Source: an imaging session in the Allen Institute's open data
# Running and gaze reshape the responses of some 1,550 neurons in mouse visual cortex

About a quarter of an hour into this recording, a mouse facing a plain grey screen began to run, and a piece of its visual cortex went quiet. The excitatory cells fell to about a third of their resting activity. They came back when the mouse stopped and fell again when it set off. Later, with pictures or a film on the screen, running usually went with 60–80% more activity in the same population.

The session holds a second surprise. The pattern that the cells produced for a given picture changed so much within two minutes that it looked as if the circuit were rewriting its code. Most of that change followed a drift of the eye by a few degrees. What these neurons say about a scene depends heavily on the animal's state and on where its eye happens to rest.

## The circuit and the experiment

Primary visual cortex receives signals from the retina by way of the thalamus. They arrive mainly in layer 4 and pass up to layers 2 and 3, whose excitatory cells send the result to other cortical areas. Each cell answers to a small part of the visual field, its receptive field. Local inhibitory cells, and inputs that signal arousal and movement, set how readily it answers.

The cells here lay 242 to 322 micrometres deep, which by depth alone is the bottom of layer 2/3 and perhaps the top of layer 4. The five-month-old male mouse made the calcium indicator GCaMP6s in its excitatory neurons, so inhibitory cells were invisible. Six stacked planes were each imaged six times a second for an hour, as part of the Allen Institute's V1 Deep Dive. Many cells showed in several planes, and 2,733 outlines amounted to an estimated 1,553 distinct neurons.

The mouse was head-fixed, free to run, and had no task. It saw drifting gratings that filled the screen or only a patch, sparse light and dark spots, 118 natural pictures, a loop of twelve pictures repeated 40 times, a two-minute film shown about eight times, and five minutes of grey. It ran for 48% of the time, typically at 30 cm/s, but sat through nearly all the gratings.

The basic responses were ordinary. The tissue's signal was halfway to its peak about 0.2 seconds after a grating appeared. Of all cells, 55% were tuned to the direction or stripe width of at least one kind of grating, and 26% had a receptive field that the spots could map.

"Activity" below means firing inferred from clear calcium transients, scaled so that the average cell over the whole hour scores 1. All measurements come from this one session in one mouse.

## Running lowers the background and raises the response

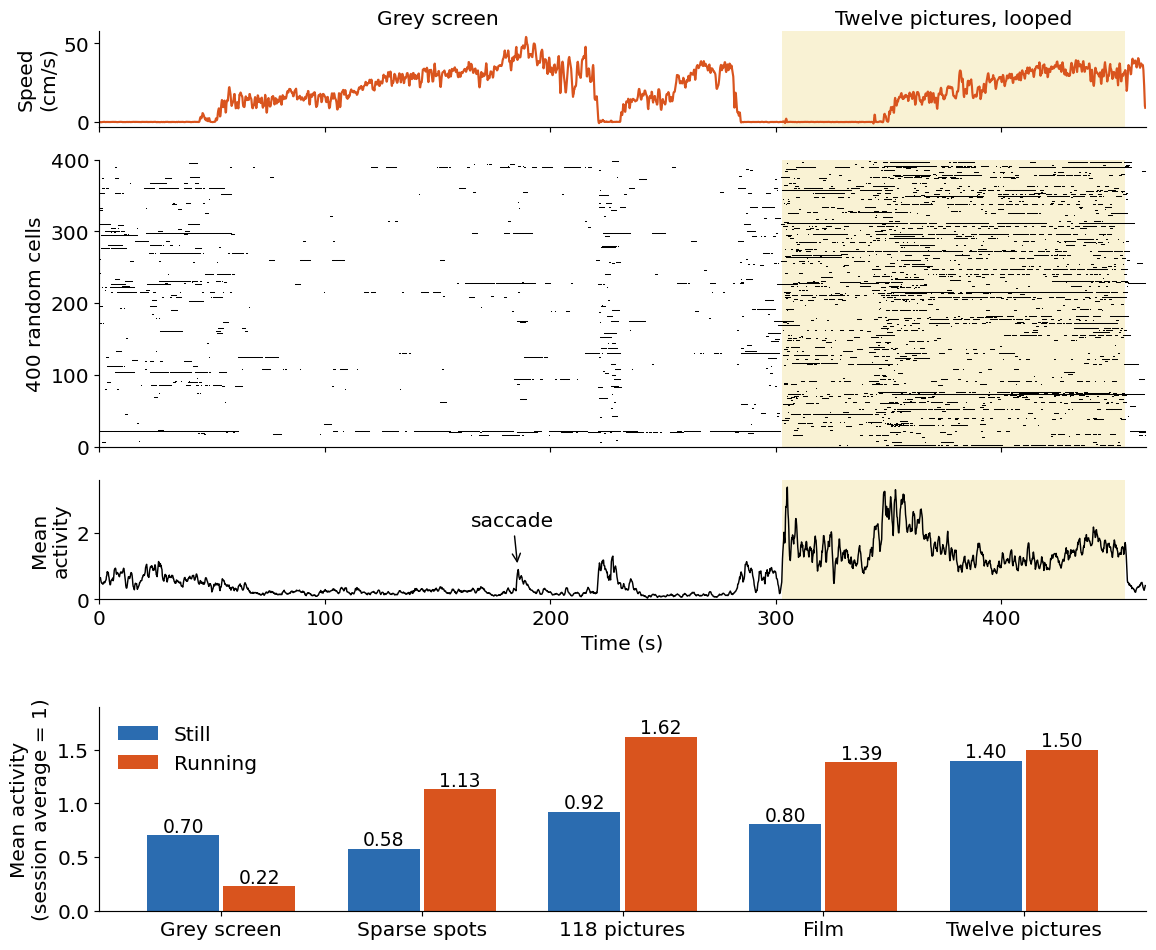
On the grey screen, mean activity was 0.70 while the mouse sat and 0.22 while it ran. The share of cells in the middle of a calcium transient at any moment, the black marks in the figure, fell from 2.1% to 0.6%. The drop appeared in both running bouts and at all six depths.

With something to look at, the sign reversed. The film is the best test, because running and sitting alternated, and running multiplied activity by 1.6 when the same moments of film were compared. The factor was 1.8 during the 118 pictures, where the running came first, while the pictures were fresh. It was 2.0 in the second block of sparse spots, the one in the figure. In the first block, however, the mouse sat throughout and activity was 1.0, nearly the running level, so sitting is not a single state. For a sitting mouse, the 118 pictures drove the population only 1.3 times as hard as the grey screen. For a running mouse they drove it about seven times as hard.

Cells shaken out of focus would not explain the drop on grey, since the same running made them brighter during pictures. Nor would slow fading, since activity returned at both stops. The size of the drop is less certain than its direction. It rests on only 62 seconds of sitting, and blank trials among the gratings gave a lower resting level, 0.4 to 0.5. Counting even the faintest calcium events, many of them probably noise, leaves running on grey at two-thirds of rest and shrinks the boosts to about 1.3.

Larger visual responses during running are well known (Niell and Stryker, 2010). The deep quiet is less expected, because a large imaging study found weak and mixed effects of running on pyramidal cells in front of a grey screen (Dipoppa and colleagues, 2018). That study did find that running excites somatostatin-expressing inhibitory cells under those conditions. Intracellular work shows that running also calms the slow voltage swings that produce spontaneous spikes (Bennett and colleagues, 2013). A plausible reading is that steadier voltage and extra inhibition hold these cells just below threshold, where they rarely fire by accident but are easily pushed over by a real input.

## The boost does not track speed

The population as a whole did not behave like a speedometer. During steady running in the film, its activity stayed within about 5% of the usual value for that scene whether the mouse ran slowly or at more than 45 cm/s. In the few long stops, activity fell to 64% between four and eight seconds, and to 52% after that.

The first four seconds of a stop depended on the eye, which often jumped as the mouse halted. Within two seconds of such a jump, or saccade, activity was about 1.4 times its usual level. Otherwise it was already down to 65%. The boost thus seems to fade quickly, with bursts around saccades hiding the fall.

Activity could also rise early and fade. In the twelve-picture loop, it climbed from 1.0 to 2.4 in the seconds before sustained running began, during a flurry of eye movements. It peaked at 2.7 and was back to 1.1 within half a minute, although the mouse kept accelerating. Over that whole block, running and sitting hardly differed (1.50 against 1.40). The sitting came first, and adaptation to pictures that returned every four seconds may have offset the boost.

Indifference to speed suits a switch of state, perhaps carried by acetylcholine or noradrenaline, better than a graded copy of the command to the legs. That is an inference. The pupil was about 40% wider during running on grey, so arousal and locomotion came together and cannot be separated here.

## A few degrees of gaze change which cells answer

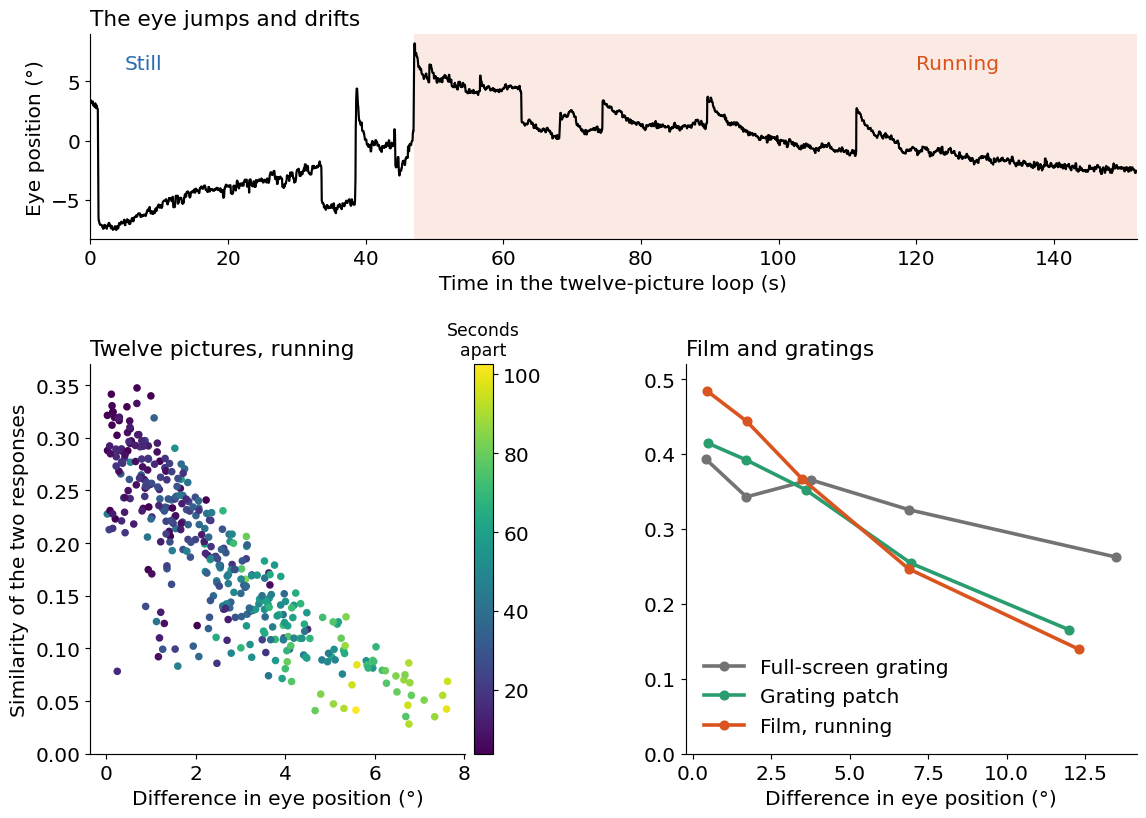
The mouse made over 300 saccades, typically of about 6°, mostly along the horizontal, and its eye drifted slowly between them. Its gaze ranged over about 17° while it sat and 8–10° while it ran. Receptive fields moved across the screen with the eye, as they should if they are fixed to the retina. That shift supplies the scale in degrees, which is good to roughly a quarter if the spots had their standard size.

The consequences were large. Similarity here is the correlation between the population's patterns on two showings of the same thing. During running, two passes through the twelve pictures had a similarity of 0.27 when eye position matched within 1°, and 0.08 when it differed by more than 5°. Eye position accounted for 72% of the variation in similarity. Elapsed time accounted for 54%, but the eye was drifting steadily one way, so the two are entangled in this block.

The film separates them, because the eye often returned to an old position. With the mouse running on both showings, similarity fell from 0.48 at matched gaze to 0.25 at a difference of 5–10°, and to 0.14 beyond that. With gaze matched, showings two minutes apart scored 0.53 and showings more than 25 minutes apart still scored 0.46. Half an hour cost the pattern less than a 4° turn of the eye.

Eye position might merely be a marker of arousal, and the gratings test that. A full-screen drifting grating looks much the same wherever the eye points, whereas a patch moves on the retina. With the mouse sitting, a 5–10° difference lowered similarity from 0.41 to 0.25 for the patch, but only from 0.39 to 0.33 for the full screen. Most of the effect is therefore probably optical: the eye slides different contours into each receptive field. Behavioural change is known to masquerade as drift in the cortical code (Sadeh and Clopath, 2022), and here gaze was a major source of it.

Saccades may also drive the cells directly. The long run on grey held one saccade in two and a half minutes of steady running, and it coincided with that stretch's only large burst, four to five times the background. A non-visual saccade signal is known to reach this area from the pulvinar nucleus of the thalamus (Miura and Scanziani, 2022). But this is a single event, and the screen's edges moved on the retina too. During the film, saccades went with 15% more activity overall but an insignificant 5% more during steady running.

## A patch drives the cells harder than the whole screen

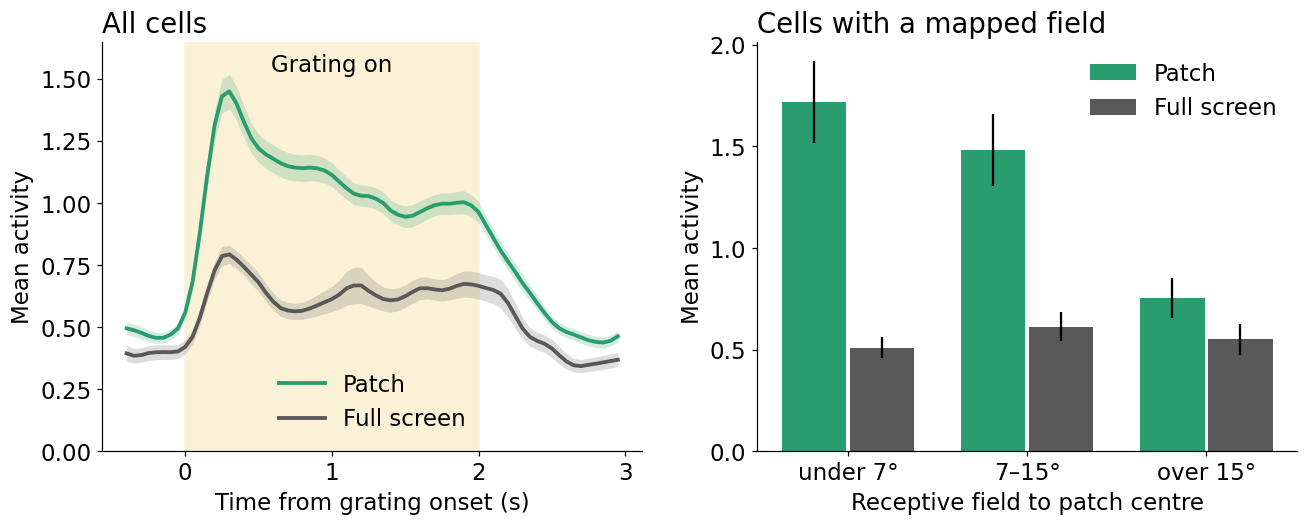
In the sitting mouse, a grating patch raised mean activity to 1.10. The same grating over the whole screen gave 0.65, not far above the blank level. The patch won both early and late in the session, and with eye position matched, though its lead shrinks to about a fifth if the faintest events are counted. Cells tuned to the patch lost a median 78% of their response to their favourite grating when it filled the screen.

The effect depended on where a cell was looking. Cells with receptive fields within 7° of the patch's centre were 3.4 times as active for the patch as for the full screen. Cells more than 15° away were only 1.4 times as active. This is surround suppression, in which a pattern that continues beyond the receptive field damps the response to it. Somatostatin cells that pool activity across the cortex are one established cause (Adesnik and colleagues, 2012). Running is known to weaken it (Ayaz and colleagues, 2013), so this sitting mouse probably showed it near full strength.

The large grating also recruited a partly different set of cells. Among tuned cells, 52% responded more than twice as strongly to the patch, but 28% responded more than twice as strongly to the full screen. Of the cells tuned to both, 94% kept their preferred orientation within 30°. Size changed which cells fired much more than what they preferred.

One result runs against the usual view that suppression builds up toward the upper layers. The patch's advantage was 1.5-fold in the two shallowest planes and 2.3-fold in the two deepest. The trend was weak from cell to cell, and the deeper cells' fields lay slightly closer to the patch, so it is only a hint.

## A few cells prefer an empty screen

The population gave no burst when a stimulus ended. Activity simply fell after gratings, and when the picture loop ended it dropped from 1.5 to 0.5 in about a second. Beginnings were different, and the first seconds of each picture block drove activity to about 3.

Cells that reliably fired when a full-screen grating vanished were very rare, a handful at most. One stood far above the rest, rising from about 4 during the grating to about 30 just afterwards. It was also very active while the mouse sat before the grey screen, so it may simply have been released from suppression.

The quiet of running on grey had its own exceptions. Just 16 cells, 1% of the population, produced about a third of the activity that remained, even when chosen from one half of the time and measured in the other. They supplied under 4% of the activity while the mouse ran through the picture loop, mostly because the other cells woke up. In the grey gap after the loop their share rose again to 27%. Nine of the 16 were less than half as active when the running mouse saw pictures or the film as when it saw grey.

Those nine resemble the suppressed-by-contrast cells known from retina, thalamus and cortex. They may inherit that property, or they may be released when stimulus-driven inhibition lifts. Either way, a blank screen leaves a small active minority within the general silence.

## Hundreds of cells are needed, and running makes them more useful

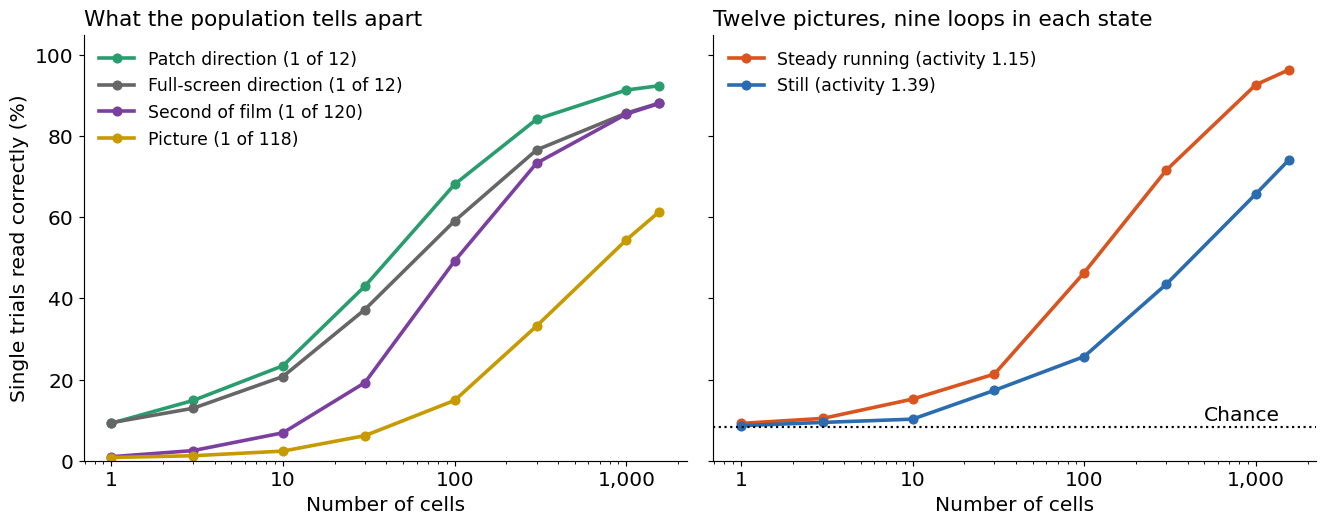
Single cells said little on a single trial. Ten randomly chosen cells identified which of twelve directions a patch was moving in on 23% of new trials, against 8% by chance. A hundred cells reached 68%, and the whole population 92%. The whole population also identified the exact second of the two-minute film 88% of the time, and which of 118 pictures was showing 61% of the time. The fixed picture orders help that last figure, because calcium lingers from one picture to the next. The need for so many cells probably follows from their sparseness, since only about 5% were active at once even during pictures.

Running improved the message even when it did not enlarge it. Over nine passes of the picture loop, the population named the picture on 74% of trials while the mouse sat. Three equally long stretches of running gave 90%, 96% and 98%. The middle one, shown in the figure, had less activity than the sitting and a similarly steady eye. There, three hundred cells in the running mouse did about as well as all 1,553 in the sitting one.

Practice is an unlikely explanation, because in the 118-picture block the running came first and the sitting last. There, with gaze matched and picture order changed, one showing was enough to recognise another about half the time during running and 16% of the time during sitting. A gaze difference of 5–10°, rare during that run, cut the running figure to 10%, so a small eye movement could cancel the whole benefit. A survey across many mice likewise found better read-out during running whether activity rose or fell, and traced it to more reliable single cells (Christensen and Pillow, 2022).

The cells also revealed whether the mouse was running. In stimulus blocks new to the read-out, a hundred cells ranked a running second above a sitting second about 84% of the time, and all cells did so about 97% of the time. On the grey screen the same read-out fell to chance, because there it was low overall activity that marked running. With overall activity made equal, it was right 93% of the time on grey too. Running therefore seems to favour some of the same cells whatever is on the screen, even though its effect on the total changes sign.

## The cells fluctuate together at rest, and like goes with like

Any two cells shared very little of their trial-to-trial variation, with an average correlation of 0.007 during the picture loop at rest. Across so many cells this adds up. Summed activity had about nine times the variance expected of independent cells while the mouse sat, and 2.3 times during steady running. On grey the figures were about 5 and 2.4. The sizes depend on how much glow from surrounding fibres is left in each cell's signal, but the direction fits the known change from a synchronised resting cortex to a desynchronised active one.

The change came early in the run. The opening surge lifted the whole population for half a minute, but on top of that slow swell the picture-to-picture variance was already down to 2.2 times the independent level. Weaker fast fluctuations thus accompanied the better read-out in all three stretches of running, and may contribute to it.

Similar cells fluctuated together most. During patch gratings, well-separated cells with closely matching tuning had a trial-to-trial correlation of 0.11, against 0.008 for cells with opposed tuning. Pairs matched on their tuning to full-screen gratings did much the same during those, 0.09 against 0.013. On grey the difference was faint, 0.010 against 0.004.

Similarly tuned cells are known to connect preferentially, which could produce such groups, and so could sharing one wandering eye. But allowing for eye position left the correlation at 0.11, whereas allowing for how strongly the rest of the population responded on each trial cut it to 0.04. Much of the apparent cooperation therefore probably comes from a common gain, which scales up whichever cells the stimulus happens to be driving. Such shared gain is known to shape correlations in cat and mouse visual cortex (Lin and colleagues, 2015).

